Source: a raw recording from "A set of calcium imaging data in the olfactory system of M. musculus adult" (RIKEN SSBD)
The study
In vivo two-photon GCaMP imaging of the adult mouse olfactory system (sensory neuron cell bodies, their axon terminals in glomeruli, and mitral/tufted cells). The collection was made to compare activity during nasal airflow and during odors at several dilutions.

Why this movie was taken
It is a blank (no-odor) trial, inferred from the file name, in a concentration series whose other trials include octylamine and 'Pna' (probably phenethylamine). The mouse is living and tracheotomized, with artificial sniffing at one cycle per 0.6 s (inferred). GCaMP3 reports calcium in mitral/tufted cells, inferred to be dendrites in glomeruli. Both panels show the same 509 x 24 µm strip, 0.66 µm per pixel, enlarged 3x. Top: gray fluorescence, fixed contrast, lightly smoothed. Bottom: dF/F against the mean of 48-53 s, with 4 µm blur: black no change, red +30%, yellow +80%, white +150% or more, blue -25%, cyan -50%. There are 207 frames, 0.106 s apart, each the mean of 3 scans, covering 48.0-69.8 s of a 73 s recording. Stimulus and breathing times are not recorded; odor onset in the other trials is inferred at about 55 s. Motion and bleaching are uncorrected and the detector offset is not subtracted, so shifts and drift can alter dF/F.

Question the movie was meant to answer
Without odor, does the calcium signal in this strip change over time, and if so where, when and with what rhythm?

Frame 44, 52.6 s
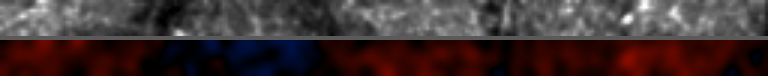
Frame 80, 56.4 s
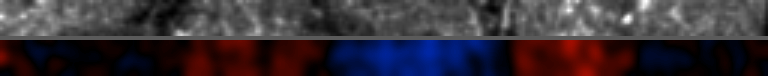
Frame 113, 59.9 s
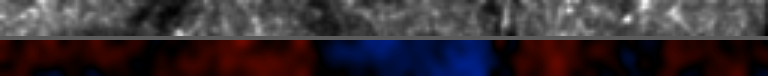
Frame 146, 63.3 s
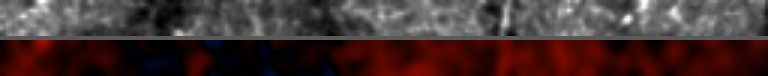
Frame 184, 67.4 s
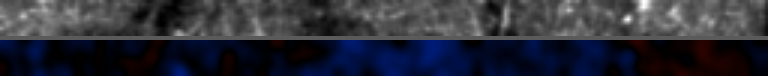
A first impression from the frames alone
About 6 s of glomerulus-specific suppression in a nominally odor-free trial. Seen: mid-strip dF/F drops at about 55.3 s, stays below its mean in almost every cycle, and is released within about one sniff near 61.4 s; the kymograph shows the block clearly. The onset is close to the inferred odor onset of the other trials, and the notes record suppression of the same glomerulus, about twice as deep, in octylamine and 'Pna' trials. Inference: a blank can contain a valve-linked stimulus (flow change, humidity, residual odor), so part of the inhibition seen in odor trials may not be odor-specific. Established: clean-air inhalation alone can suppress some mitral/tufted cells.

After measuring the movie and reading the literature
Odor-free trial still dims one glomerulus on cue
In a single mouse recording labelled as having no odor, one small unit of the smell system dimmed for about six seconds while its neighbor brightened, at the times when odor would normally switch on and off, so something in the blank delivery itself probably acted on the nose.

In the olfactory bulb each glomerulus collects input from one receptor type, and the dendritic tufts of mitral and tufted cells carry its output. Two limits come first: only one blank could be examined, and no valve, flow or odor record exists, so the cause could not be tested.

In that blank the middle tuft loses about a fifth of its fluorescence for six seconds and recovers. This is real: 10 of 10 sniff cycles in the window are about -16% or lower, against 0 of 60 before onset across five movies. The image does not move, and tissue structure is preserved in the dimmed tuft while the next tuft is unchanged. Frame averaging and blur cannot make neighbors change in opposite directions. Still, the tuft was already sagging, and the abrupt step is only about ten points. The sniff rhythm continues, about a third smaller.

Timing is the main evidence about cause. Fits given no times place the fall at 55.20-55.41 s and the release at 61.44 s; in 4 of 4 odor trials the same tuft falls at 55.09-55.41 s, and the right neighbor's octylamine 1:2700 response ends at 61.55 s. In two of the odor trials the suppression outlasts the window and gives no offset. The right neighbor brightens to about 30% and fades. A delivery-linked stimulus is therefore likely, though one blank cannot exclude coincidence.

What the stimulus was stays open. The right neighbor rises early in 2 of 2 octylamine trials and in the blank, but in 0 of 2 'Pna' trials, and amines can act at very low concentrations. Against trace odor, a process in the left gap rises in 4 of 4 odor trials by 161-223% late, and by 1% in the blank; the later blank profile resembles Pna 1:100 best; and even a pre-stimulus profile correlates 0.67 with an odor trial. A flow, humidity or solvent change fits the silent process, but sniff phase is stable and cycle size grows in only two tufts. I rate trace odor 45%, another valve-linked cue 43%.

So the first reader's general inference is supported, while its consequence, that part of odor-trial inhibition is not odor-specific, is untested: with trace octylamine it would be odor after all. The circuit is unknown; in 'Pna' 1:900 the tuft is suppressed without excitation of its right neighbor.

The nearest opened paper reports single cells suppressed by clean inhalation, and incomplete odor clearance. What is left as new is a delivery-window block in one tuft, once. The likely source paper could not be opened and may show it. Repeated blanks with a valve log would decide.

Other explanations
(1) Valve-linked change in flow, pressure, humidity or temperature, or solvent odor, about 43%. For: the strongly odor-driven gap process is silent; cycle size grows in the left tuft (14.4 to 17.9%) and right neighbor (23.9 to 32.4%), each 2nd of 36 shifts. Against: no general change of sniff timing (phase 0.57/0.57 left, 0.91/0.88 second, 0.52/0.50 far right); second and far-right tufts barely change in cycle size. No flow trace exists.
(2) Spontaneous fluctuation coincidentally aligned, about 8%. For: one blank, a 22 s excerpt, a decline before onset and a later sag. Against: 0 of 60 pre-window cycles as low, two aligned edges.
(3) Mislabelled or failed odor trial, about 3%: the blank label comes from the file name.
(4) Motion, focus, bleaching or display, about 1%.
Circuit cause, untested: inhibition from excited neighbors is compatible, but in Pna 1:900 the mid tuft falls at once while the right neighbor is at or below baseline, so that neighbor is not required. The gap process or unseen glomeruli could drive it in odor trials; the gap process cannot in the blank. Reduced sensory input is equally possible; sensory terminals were not imaged.

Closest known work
Nearest: PMC6597857 (opened): mitral/tufted cells can be suppressed by inhaling clean air alone (21/231 superficial tufted, 2/89 mitral cells), and transients after odor are attributed to incomplete clearance. Same: odor-free suppression, and residual odor as a recognised cause. Differs, and what is left as new: those are single cells locked to each inhalation; here one tuft is lowered for a 6 s delivery-window block on top of ongoing sniffs, in one blank.
PMC11908152 (opened): tufts of mitral/tufted cells suppressed by odor in a concentration-dependent way; in its model the highest-affinity glomeruli only decrease. Differs: odor present.
PMC9352350 (opened): most odorants work at picomolar to nanomolar levels, amines strongly drive putative TAAR glomeruli; washing limits carry-over. Makes trace amine plausible; no blank suppression in the passages read.
PMC7378796 (opened): air flow matched and lines flushed to limit tactile and contamination cues. A method statement, not a result.
PMC3027679 (opened): deodorized airflow alone drives a slow rhythm in rat; flow changes spontaneous firing of some mitral/tufted cells. Differs: electrophysiology, rat, sustained flow levels.

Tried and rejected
Spontaneous event of this size: 0 of 60 pre-window cycles, but unlikely rather than excluded. Motion or focus: rejected. Uniform sniff change: phases stable. Loss of the sniff rhythm in the tuft: rejected, it shrinks by about a third. Identifying the odor by whole-profile correlation: weak, because the shared mid-tuft drop inflates it, the late profile prefers Pna 1:100, and a pre-stimulus profile correlates 0.67 with Oca 1:2700. The unaligned bright-process trace in a check looked different between octylamine and Pna; after alignment it falls in 4 of 4 odor trials and the blank, so the earlier contrast was partly misalignment. Narrow gaps as background: rejected, the left holds an odor-responsive process and the third mixes in tuft signal. Phases across movies are not comparable, as sniffing is not locked to the clock. 'About half as deep as with odor' holds roughly (-19.5 versus -32 to -37%), but F offset is unknown. Searches found no published blank response to valve switching; a last search was refused.

